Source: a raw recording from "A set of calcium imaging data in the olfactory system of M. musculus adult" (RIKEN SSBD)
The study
Two-photon GCaMP calcium imaging in living adult mice at several stages of the olfactory system (sensory neuron cell bodies, their axon terminals in olfactory bulb glomeruli, and mitral/tufted cells), comparing activity during nasal airflow and during odors at several dilutions.

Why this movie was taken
It is one of a series of repeated trials at different airflow rates (50, 100, 200 and 300 in the listed files, probably mL/min); this is rate 200, field anterior2, trial 2. GCaMP (variant not recorded) reports calcium in olfactory sensory neuron axon terminals in glomeruli. Both panels show the same 509 x 509 µm field, 1.99 µm per pixel. Left: fluorescence in gray, fixed contrast, lightly smoothed. Right: dF/F against the mean of 0-9 s, blurred by 4 µm: black no change, red +12%, yellow +32%, white +60% or more, blue -10%, cyan -20%. There are 104 frames, 0.429 s apart, as a 3-frame running mean, from 0.0 to 44.2 s. Airflow times were not recorded; onset near 13 s is only inferred from other sampled trials in the series, and the end is unknown. There is no motion or bleaching correction, and the detector offset is not subtracted. The scan is too slow to resolve sniffs; fast flicker or banding may be aliasing.

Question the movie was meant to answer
Does calcium in the sensory axon terminals change with nasal airflow at this rate, and if so when and in which glomeruli?

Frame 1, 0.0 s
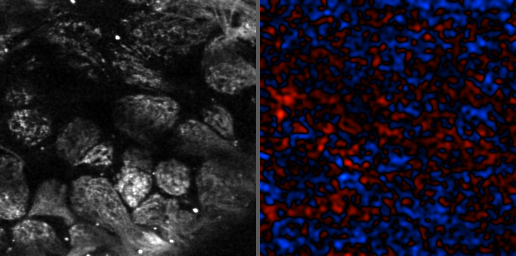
The olfactory sensory neurons send their axons from the nasal epithelium to the surface of the olfactory bulb. There, neurons expressing the same odorant receptor generally converge on shared glomeruli and release glutamate onto mitral/tufted and periglomerular cells. The GCaMP-bearing axons show this layout: streaming fibres, probably olfactory nerve layer, run between and over rounded, finely textured glomeruli roughly 50-100 µm across, while the dark gaps are probably unlabelled periglomerular cells, vessels or tissue outside the focal plane. Resting brightness differs between glomeruli, but this may reflect expression, axon density or depth as much as calcium.

When spikes reach the terminals, voltage-gated calcium channels open, so GCaMP reports the presynaptic calcium that drives release. In other work, many sensory neurons also respond to air pressure through the same cAMP cascade used for odors. This trial asks which glomeruli are recruited by flow without an added odor.

The terminals are now in their pre-flow baseline state, probably with some ongoing spontaneous or breathing-linked input. Small rises and falls are intermixed, and no glomerulus stands out as a filled, coherent unit, even in the close-up. The weak horizontal grouping could be breathing sampled line by line, slight motion or noise, so it is not evidence of glomerular activation.

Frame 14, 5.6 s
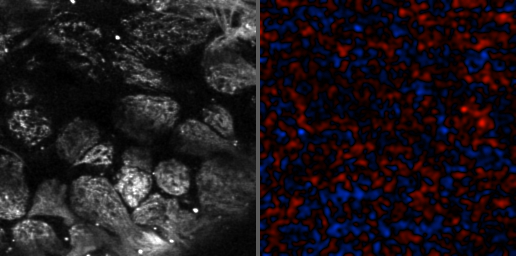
The sensory terminals stay at resting calcium through 5.6 s, with no glomerulus switching on. Changes remain mostly within about 10% and do not persist. A weak rise across several glomeruli in the lower field around 1.7 s has faded by 4.7 s, and part of that region is slightly below baseline now. Part of one coarsely textured glomerulus brightens at 4.7 s but loses that pattern by 5.6 s. Adjacent gains and losses there at 2.6 s make slight tissue movement a plausible cause.

This steadiness does not mean the axons are silent. In other work, olfactory sensory neurons fire spontaneously, partly because their receptors have basal activity. A glomerulus pools the axons of very many such neurons, so unsynchronised spikes should average into a nearly constant signal. A sustained rise filling a glomerulus would therefore suggest shared drive, such as airflow. The broad bands crossing glomerular borders could be aliased breathing or motion.

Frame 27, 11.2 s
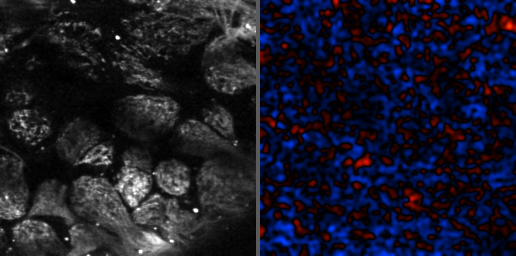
The sensory terminals remain at rest, and the field drifts slightly below its baseline instead of rising. Small decreases of a few percent cover much of the lower field by 7.3-8.6 s, ease at 9.4-10.3 s and are widespread again at 11.2 s. They ignore glomerular borders, so synchronised presynaptic calcium loss in separate receptor-defined axon populations is unlikely. Mild bleaching, a small focus shift or haemodynamic absorption are likelier causes, perhaps with aliased breathing.

More persistent are two small gains: one at the lower edge of the small, coarsely netted glomerulus, from 8.6 s to now, and another at the upper margin of a streaked glomerulus, from 10.3 s. Each covers only part of a glomerulus. Local axon activity is possible, but slight tissue displacement fits better, since another netted glomerulus shows adjacent gains and losses at 9.4 s. No flow-like recruitment is visible, consistent with the inferred onset still being ahead.

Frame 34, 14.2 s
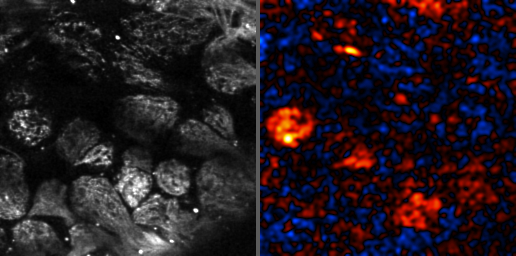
The first clear glomerular activation begins between 13.3 and 13.7 s, when presynaptic calcium rises together across sensory terminals that probably share a receptor. The isolated netted glomerulus leads among the glomeruli, partly lit at 13.7 s and filled by 14.2 s at roughly 5-25%, with a hotter spot near 60% at its lower edge. A short axon bundle in the upper-left mesh rises at least as fast, to about 20%. The streaked glomerulus and the small coarsely netted one reach about 5-15%, with a weaker patch at the top margin.

Filling to the glomerular border, without paired losses, fits spike-driven calcium entry better than the displacement suspected earlier. The brightest glomerulus and its round neighbour barely change, arguing against a field-wide artefact. The timing matches the inferred airflow onset, and five repeats at rates 50-300 turn on at the same moment, so flow is probably recruiting selected receptor populations, through mechanosensitivity or faster delivery of trace odorants; the movie cannot separate these. In other work about half of glomeruli respond to airflow, with amplitudes that differ between them [PMC13116878]. The running mean and GCaMP kinetics blur onset, so apparent differences in latency are not reliable.

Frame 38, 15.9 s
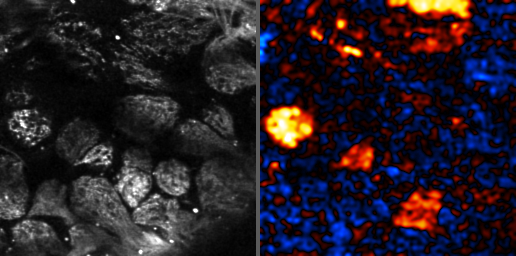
Flow-period drive to selected sensory axon populations strengthens and then holds, so presynaptic calcium entry now roughly balances its removal in the earliest responders. The isolated netted glomerulus climbs fastest up to about 15.0 s, then levels near 30% on average, with strands from about 15 to 50%. The small netted and streaked glomeruli settle at a lower plateau of about 10-20%, their boundaries now clearer. Holding a plateau for about a second suggests continuing spike input rather than one brief burst, although the running mean and GCaMP decay hide any sniff-by-sniff pulses.

Axons at the top margin build more gradually, from a weak patch to about 20-50% by 15.9 s, and part of the loose mesh below them joins from about 15.0 s. Slower receptor recruitment or trace-odor build-up could explain this.

Other axons lose calcium signal as these gain it. A small pale glomerulus at the lower edge begins to sink at about 15.4 s, reaching about 5% below baseline, and a patch cut off by the left edge is already about 10% down. Both lag or outlast the first rise and stay compact while their neighbours hold, so flow may also be reducing tonic drive to particular populations. The upper-right glomerulus dips by only a few percent, which focus drift or haemodynamics could also produce.

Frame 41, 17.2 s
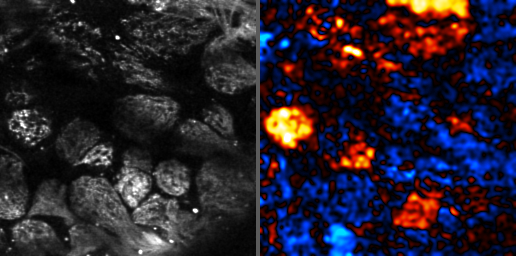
Airflow drive to the recruited sensory axons continues, with presynaptic calcium entry and clearance still near balance about 3-4 s after onset. The isolated netted glomerulus holds near 30% on average and the small netted and streaked ones near 10-20%, so fast receptor adaptation has not visibly ended their input. The top-margin axons also stay high, while the mesh below them fills in and one short bundle in the upper-left mesh brightens from about 30 to 40%, probably as more fibres join.

A small rise near the border between two right-hand glomeruli persists and widens slightly, but fills neither. It could be a few axons or a responding glomerulus mostly out of focus.

The pale lower-edge glomerulus sinks from about 5 to 14% below baseline, while tissue beside it stays level. Its axons may be losing receptor-driven tonic firing, for example because flow clears a background odorant. Presynaptic inhibition through GABA-B or D2 receptors is possible, but GABA-B inhibition of these terminals is reported to be largely intraglomerular [PMC7335155], so active neighbours would not readily impose it. Pressure changes suppressed dorsal glomeruli mildly in another study [PMC6768483]. Weaker decreases of a few percent across the right and lower field cross glomerular borders, better fitting increased blood volume or focus drift.

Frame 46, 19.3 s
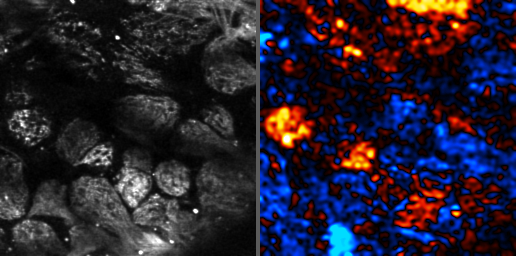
Drive to some recruited axon populations wanes, so presynaptic calcium clearance outpaces entry there. The isolated netted glomerulus falls from about 30% to 16-17% on average between 18.0 and 18.9 s and then stops falling, with its lower-edge hot spot outlasting the rest. The short bundle dims over the same second, from about 40 to 25%, the upper mesh weakens and the streaked glomerulus becomes patchier. The small netted glomerulus gains slightly and the top-margin axons fade only slightly. This unevenness argues against a simple end of airflow and fits receptor adaptation, in which calcium-calmodulin desensitises the cilia's cAMP-gated channels, or presynaptic inhibition within the active glomeruli. A change in breathing could also lower input to the first two together.

The pale lower-edge glomerulus sinks steadily to about 20% below baseline, staying compact. Its axons may be losing tonic input, perhaps because flow clears a background odorant.

The large oval glomerulus gains along its upper rim while losing signal just beneath, which suggests slight displacement of a micron or less. The small right-hand rise also borders a loss, weakening the earlier idea that it marks active axons.

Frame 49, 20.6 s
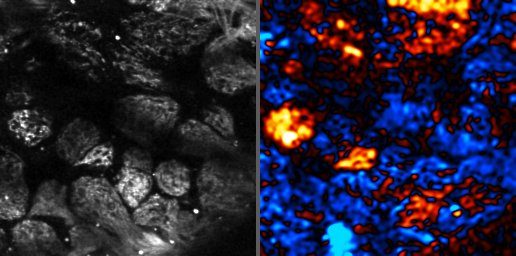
Airflow drive to several recruited axon populations partly recovers, so presynaptic calcium entry again exceeds clearance. The isolated netted glomerulus refills to its border, climbing steadily from about 17 to 23% on average between 19.3 and 20.2 s, while the small netted glomerulus peaks at about 20% on average, near 35% in its brightest strands, at 20.2 s. The short bundle also strengthens, from about 25 to 31%, while the top-margin axons simply hold.

This near-simultaneous rebound weakens the earlier idea of progressive receptor adaptation. A shared fluctuation in input, such as changing breathing, is more likely, although slow sampling of sniff-locked calcium or a focus shift could contribute. The streaked glomerulus stays patchy and does not clearly join, so recovery is not uniform.

The pale lower-edge glomerulus stops sinking at about 22% below baseline from 19.7 s. That it stays compactly depressed while others recover fits a local loss of tonic input better than a fluctuation shared by all axons. The small right-hand rise breaks up by 20.2 s, making sustained axon recruitment there unlikely.

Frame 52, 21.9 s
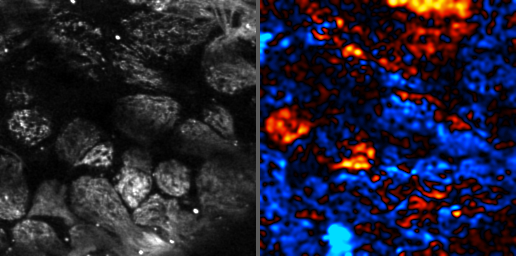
Presynaptic calcium falls again in the most responsive sensory axons, while other recruited populations keep their drive. The isolated netted glomerulus drops from about 24 to 8% on average, mostly after 21.0 s, and its lower-edge hot spot fades too. The short bundle dims over the same period, from about 31 to 21%. The small netted glomerulus loses only a little and the top-margin axons stay near 25%, so airflow input has probably not ended altogether.

The isolated glomerulus and the bundle lie far apart, yet their earlier dip, rebound and present fall run together, which points to a shared change in receptor input, perhaps through breathing. Tissue displacement explains this poorly. It is only about a micron or less, too small to remove most of the signal summed over a whole glomerulus, and the gain and loss across the large oval glomerulus were already strong at 17.6-18.0 s while the isolated glomerulus was still bright. Adaptation in the strongest responders remains possible.

The streaked glomerulus breaks into thin alternating gains and losses, so displacement does matter there, on top of a falling average. The pale lower-edge glomerulus holds near 22% below baseline, its decline levelled off.

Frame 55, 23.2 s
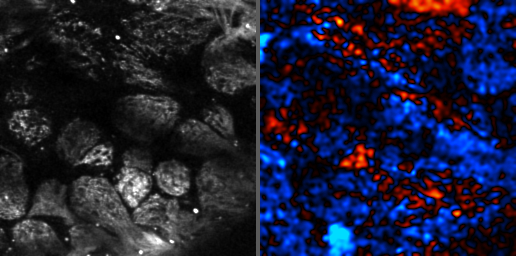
Shared drive to the recruited sensory axons now appears to be withdrawn, leaving presynaptic calcium clearance ahead of entry in all the main responders. The isolated netted glomerulus falls from about 8% to near zero on average, leaving scattered patches and no longer filled to its border. The small netted glomerulus declines from about 16 to 8%. The top-margin axons, little affected by the earlier dip, fall from about 24 to 11%, and the short bundle from about 21 to 7%, while the mesh beneath fragments.

Falling together over about a second, these populations fit an end or weakening of airflow some 9 s after onset, with GCaMP decay slowing the apparent return. In most sampled repeats, however, the isolated glomerulus falls fastest near 24-25 s, so either flow ended sooner in this trial or input weakened while it continued. Displacement explains the fall less well, because the paired gain and loss in the large oval glomerulus does not grow with it.

The pale lower-edge glomerulus becomes shallower, from about 22 to 18% below baseline. Its tonic input may be starting to return just as the responders lose theirs, which supports one common change in stimulation.

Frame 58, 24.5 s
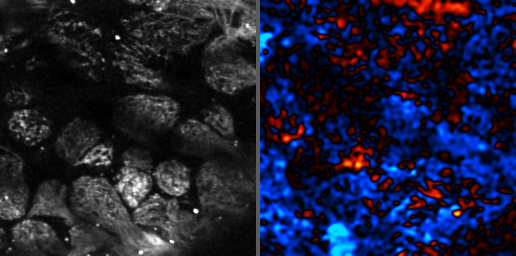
Most recruited axons stay near the low calcium level reached by 23.2 s, with only a slow further decline. The mesh beneath the top margin stays near baseline and the top-margin axons ease slightly to roughly 3-14%. In the isolated netted glomerulus, whose average is back at baseline, the remaining patches in the upper part fade and the signal shrinks to a crescent along the lower edge, beside small losses. That pairing suggests much of the residue is displaced bright texture rather than presynaptic calcium.

The small netted glomerulus keeps about 6% on average, with a spot at its lower edge reaching about 25%. Some sensory input may persist there, but the same edge was raised before flow, so drift probably contributes.

The pale lower-edge glomerulus continues to recover slowly, to about 17% below baseline from a low of about 22% at 21.9 s. Its return alongside the decay of the responders fits weakened or ended airflow somewhat better than separate adaptation in each population, though the slowness of both leaves adaptation possible.

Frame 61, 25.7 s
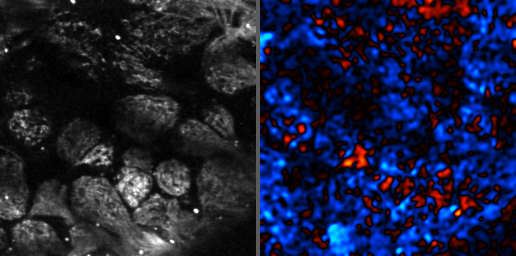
The recruited sensory axons move further toward resting presynaptic calcium, with clearance still slightly ahead of entry. The top-margin axons break from a nearly continuous strip into patches averaging about 5%, and the mesh beneath them stays near baseline. In the isolated netted glomerulus, the lower-edge crescent breaks into a few spots flanked by losses and the average dips a few percent below baseline, so little coherent activity remains there.

The pale lower-edge glomerulus goes on recovering, from about 17 to 14% below baseline. If its axons had lost tonic input during flow, that input may be returning. This adds to the case that airflow has ended or weakened, although the change is small and slow.

The small netted glomerulus still averages about 5%, with strands near 15%. The paired gain and loss in the large oval glomerulus fades while fine pairs sharpen in the upper-right one, so tissue position is probably still shifting and may sustain part of that residue.

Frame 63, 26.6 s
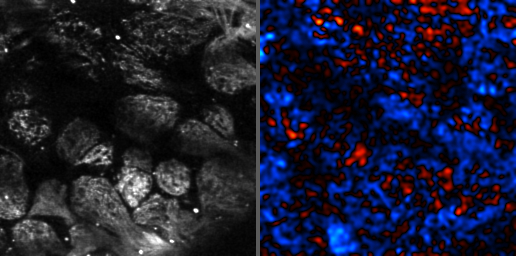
Most sensory terminals are now near resting presynaptic calcium, and the slowest responder begins to follow. The small netted glomerulus loses its lower-edge spot, which falls from about 20 to 12%, and averages about 3%. Calcium clearance after reduced spiking could explain this, though tissue movement may share in it.

The pale lower-edge glomerulus continues to recover, from about 14 to 11% below baseline. These opposite movements toward rest fit withdrawal of flow and argue against a uniform brightness drift, but both are small.

The isolated netted glomerulus keeps only a patchy lower-edge crescent with a loss just below it, so this is probably displaced texture more than renewed input. The upper-rim gain and loss beneath in the large oval glomerulus, which had faded by 25.7 s, is back by 26.6 s, so slow or breathing-linked movement persists. The top-margin axons dip and return within two frames, and a few spots in the upper-left mesh brighten without forming a coherent unit; neither establishes fresh recruitment.

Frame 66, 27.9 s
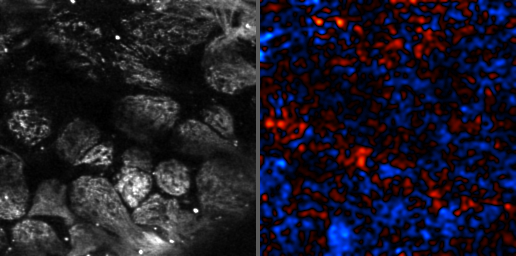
Sensory terminals stay near resting presynaptic calcium, and broad losses across the middle and right of the field ease steadily toward baseline between 26.6 and 27.9 s. This recovery crosses glomerular borders and coincides with the fading of both the upper-rim gain and the loss beneath it in the large oval glomerulus. Tissue settling back into position, or blood volume returning to its earlier level, therefore fits better than many axon populations changing together.

The top-margin axons lose more of their strip, leaving scattered gains in the mesh below, as expected if flow-driven calcium is still clearing. The isolated netted glomerulus regains patches of roughly 10% in its upper and middle part by 27.5 s, but does not refill to its border and averages only 2-3%. A small breathing-linked input is possible, though the simultaneous positional change makes shifted texture at least as likely.

The small netted glomerulus holds near 4%, with strands near 11%. The pale lower-edge glomerulus rises from about 11 to 9% below baseline by 27.0 s and then pauses, so its recovery is well over half complete.

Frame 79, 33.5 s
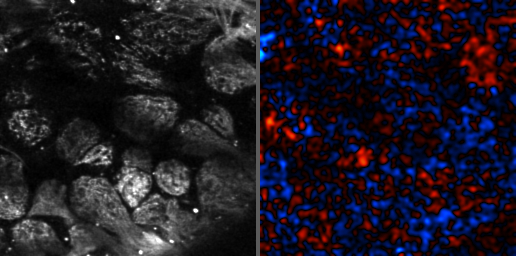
The compactly depressed axon population returns close to resting presynaptic calcium, while a flow-responsive glomerulus fires up again briefly and a different one begins to rise. The pale lower-edge glomerulus climbs from about 9% below baseline to within 2-3% by 31.8-33.5 s, so the pause at 27.0-27.9 s was brief. Returning tonic input or lifting inhibition after flow would explain this, though slow refocusing could too.

The small netted glomerulus, which has decayed to about 2% by 28.7-29.2 s, rises again to about 9% on average at 30.5 s, with its lower-edge spot near 40% at 30.0 s, and falls back to about 4% by 31.7 s. Tissue position is steady meanwhile, so a bout of spontaneous or breathing-linked spiking in these axons fits better than displacement. Repeats also show a persistent, fluctuating signal in this glomerulus after flow.

The upper-right glomerulus, which dipped during flow, gains from about 31.8 s. At 32.6 s it is part of a broader upper-field rise, but by 33.5 s it stands out at about 3% on average, with patches near 10%. Rebound or spontaneous input is possible; in one rate-50 repeat the same glomerulus rises by about 30% after flow. The isolated netted glomerulus thins to left- and lower-edge gains opposite a right-edge loss, better fitting displacement.

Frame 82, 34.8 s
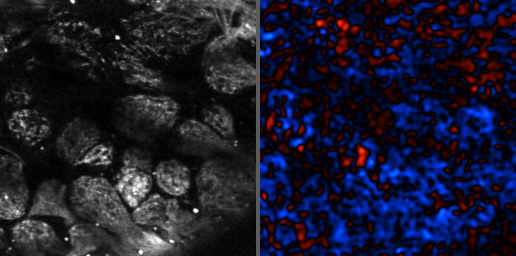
Sensory terminals show no new recruitment; instead, the lower and right-hand field sinks from mixed small changes to losses of a few percent to about 10%, mostly between 33.5 and 34.3 s. The losses cross many glomeruli and the gaps between them, so separate receptor-defined axon populations are unlikely to be losing presynaptic calcium together. Blood volume, focus drift or aliased breathing fits better, as in the similar pre-flow dips.

The upper-right glomerulus loses its coherent gain over the same second, leaving only patches. Its rise was therefore short-lived and may have shared the field-wide fluctuation, so I now give less weight to the rebound or spontaneous input suggested at 33.5 s. The pale lower-edge glomerulus dips again to about 5% below baseline, little more than its neighbours.

The small netted glomerulus keeps its lower-edge spot near 15%, but narrowed and with a loss alongside it, and its average is only about 1%, so little flow-driven calcium can remain. The isolated netted glomerulus loses more of its edge gains, in keeping with a resting state.

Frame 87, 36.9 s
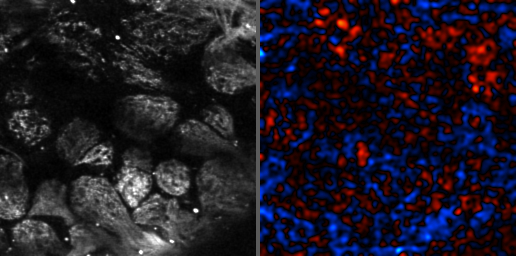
Most sensory terminals remain near resting presynaptic calcium, while the broad losses lift without any lasting flow-like recruitment. Recovery begins across the middle glomeruli by about 35.6 s and reaches the next row by 36.0-36.5 s, leaving mainly the lower margin depressed by 36.9 s. Because this progression ignores glomerular borders, blood volume, focus drift or breathing sampled line by line fits better than calcium returning in many separate receptor populations.

The upper-right glomerulus brightens again, from scattered spots at 36.0 s to patches of roughly 10-15% by 36.9 s, though its average gain is under 3%. Its second rise in about 3 s again accompanies an easing of the wider losses, supporting a shared fluctuation, though intermittent spontaneous input could contribute. A few strands of the upper-left axon mesh also brighten by about 10-20%, too locally to establish renewed drive, while the flow-sensitive axons at the top margin stay slightly below baseline.

The small netted glomerulus keeps a narrowing lower-edge spot near 10-14%, while the loss beside it weakens, consistent with shifted texture partly settling back.

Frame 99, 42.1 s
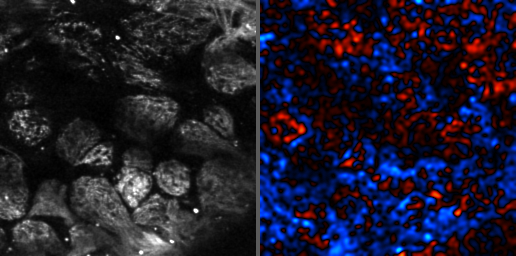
Most sensory terminals stay near resting presynaptic calcium, with no clear return of flow-like activity. The isolated netted glomerulus becomes patchy from 37.8 s, and its patches cover much of its area at 38.6-39.5 s while the lower field sinks by 2-3%. Its average gain is only 2-3%, however, barely beyond its resting fluctuations, so spontaneous or breathing-linked spiking is only a weak possibility. By 42.1 s only a rim along its lower and right edges remains, with a loss just outside, so displacement probably dominates now.

Tissue shift is also clearest elsewhere at 42.1 s: the bright and round glomeruli lose signal along their upper margins, and the small netted glomerulus trades its fading spot for alternating gains and losses.

The upper-right glomerulus falls from about 2-3% to just below baseline at 38.6-39.5 s, when the field losses deepen, and returns to about 2% as they ease. This strengthens the view that it follows a shared fluctuation. The pale lower-edge glomerulus sinks slowly to about 7% below baseline by 40-41.6 s while tissue beside it is only 1-2% down, so its axons may be losing some tonic input again, although local drift could do the same.

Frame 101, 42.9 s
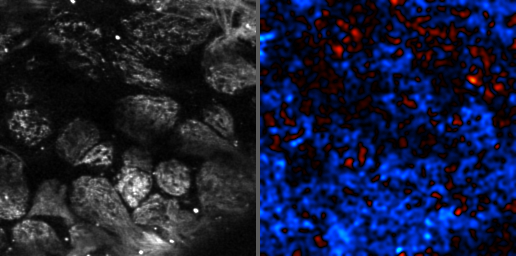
The sensory terminals show no new calcium rise; instead, small losses of a few percent to about 10% spread from the lower glomeruli through the middle of the field. Because these losses develop within about a second and ignore glomerular borders, blood absorption or a focus change explains them better than simultaneous calcium loss in many receptor populations. Gradual bleaching is unlikely, since the field was back at its starting brightness at 32-33 s.

The isolated netted glomerulus loses most of its residual rim by 42.9 s, consistent with the tissue settling and no continuing drive to its axons. The paired gains and losses around the bright and round glomeruli also soften into a more even loss. Sideways displacement is therefore easing while the field dims, so the two probably have partly separate causes.

The upper-right glomerulus shrinks to scattered gains, leaving little support for coherent spontaneous input there. The small netted glomerulus keeps two small patches near 10%, too local to show lingering flow-driven activity. The pale lower-edge glomerulus reaches about 10% below baseline, again deeper than its surroundings.

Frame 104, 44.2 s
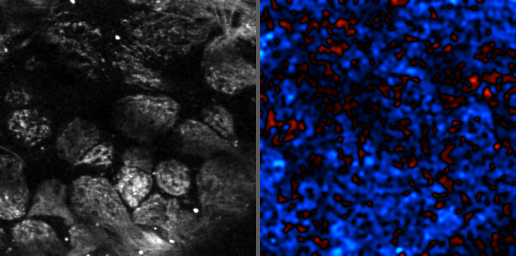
The sensory terminals end the recording near resting presynaptic calcium, with no flow-like recruitment. Losses of a few percent to about 10% still cross many glomeruli, easing only slightly into mixed small changes in the middle of the field by 44.2 s. Their sudden start again fits blood absorption or focus drift better than shared calcium loss.

The isolated netted glomerulus regains a left-edge patch at 43.3 s and a few more across its middle by 44.2 s, at roughly 10%, but its average stays just below baseline, so no input is needed to explain them. The small netted glomerulus keeps only a thin streak beside a loss, probably shifted texture, so its flow response has essentially cleared. The upper-right glomerulus holds a few local spots, and the pale lower-edge one stays about 9% down, deeper than its surroundings.

Overall, a few axon populations rose from about 13.5 s and fell mainly between 21 and 23.5 s, while one glomerulus sank and recovered. Repeats show the same responders and the same depressed glomerulus at the same onset, so selective airflow drive is well supported. Because their decay usually comes later, near 24-25 s, the end of flow and weakening of input during flow cannot be fully separated here.

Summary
Sensory neurons sharing an odorant receptor send their axons to common glomeruli, where spikes open calcium channels and trigger glutamate release; GCaMP reports that presynaptic calcium. From 0 to about 13 s the terminals stayed near rest, with only weak changes that ignored glomerular borders. From 13.3-13.7 s a few populations rose: the isolated netted glomerulus reached about 30% on average by 15-16 s (strands 15-50%), the streaked and small netted ones about 10-20%, and top-margin axons about 35%, more gradually. Most other glomeruli did not rise. One pale lower-edge glomerulus sank from about 15.4 s to 22% below baseline by 19.7 s, and a patch at the left edge fell by 10-13%. The main responder and a distant axon bundle dipped together around 19 s and rebounded near 20.5 s; they then fell, with the others following by 23.5 s. The depressed glomerulus began recovering at about 22 s and neared baseline by 32-33 s. The small netted glomerulus rose again briefly at 30-31 s. Other late fluctuations were small, and many fit tissue shift of about a micron, focus change or blood volume better than spiking.

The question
Yes, at this rate, with limits. Calcium in selected sensory terminals rises from 13.3-13.7 s. The 14.2-17.2 s frames show gains filling the isolated netted, small netted and streaked glomeruli, plus top-margin axons and mesh, while most neighbours stay flat or dip slightly; the 0.0 s frame lacks this pattern. Five sampled repeats of this field turn on the same axons at the same time, so a timed stimulus, probably the airflow, drives them. The responses fall fastest at about 21.7-22.9 s here, but near 24-25 s in most repeats, so flow ending cannot be separated from input weakening during flow. One repeat each at rates 50 and 300 suggests that amplitude grows with flow: the isolated glomerulus averages about 17% at 50, 28-35% at 200 and over 50% at 300. More trials are needed to confirm this. Mechanosensitivity cannot be separated from trace odor.

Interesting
1. The pale lower-edge glomerulus darkens compactly while others rise (17.2, 24.5 s) and recovers by 33.5 s. It does so in every sampled repeat, and most deeply in the rate-300 one, so the loss is well supported. Its axons may lose receptor-driven tonic input. Presynaptic inhibition is less likely, since GABA-B inhibition of these terminals is reported to be largely intraglomerular [PMC7335155]; in another study, pressure changes mildly suppressed dorsal glomeruli [PMC6768483]. Confidence in a neural cause is moderate. Test it with a calcium-insensitive reference fluorophore, GABA-B and D2 blockers, and imaging of the sensory cell bodies.

2. Drive fluctuates during the flow period: the isolated netted glomerulus and the short bundle dip together near 19 s and recover by about 20.5 s, while the top-margin axons hold. Because these structures are far apart and the tissue moves only about a micron, a shared change in receptor input, perhaps breathing, is more likely than displacement. Confidence is moderate. Test with recorded respiration, faster motion-corrected imaging and clean-air flow steps.

3. The small netted glomerulus decays to about 2% and then rises to about 9% on average at 30-31 s, with tissue position steady. Repeats also show a fluctuating signal there after flow, so spontaneous or breathing-linked spiking in this receptor population is plausible, with moderate confidence. Test with long no-flow recordings, respiration monitoring and naris occlusion.

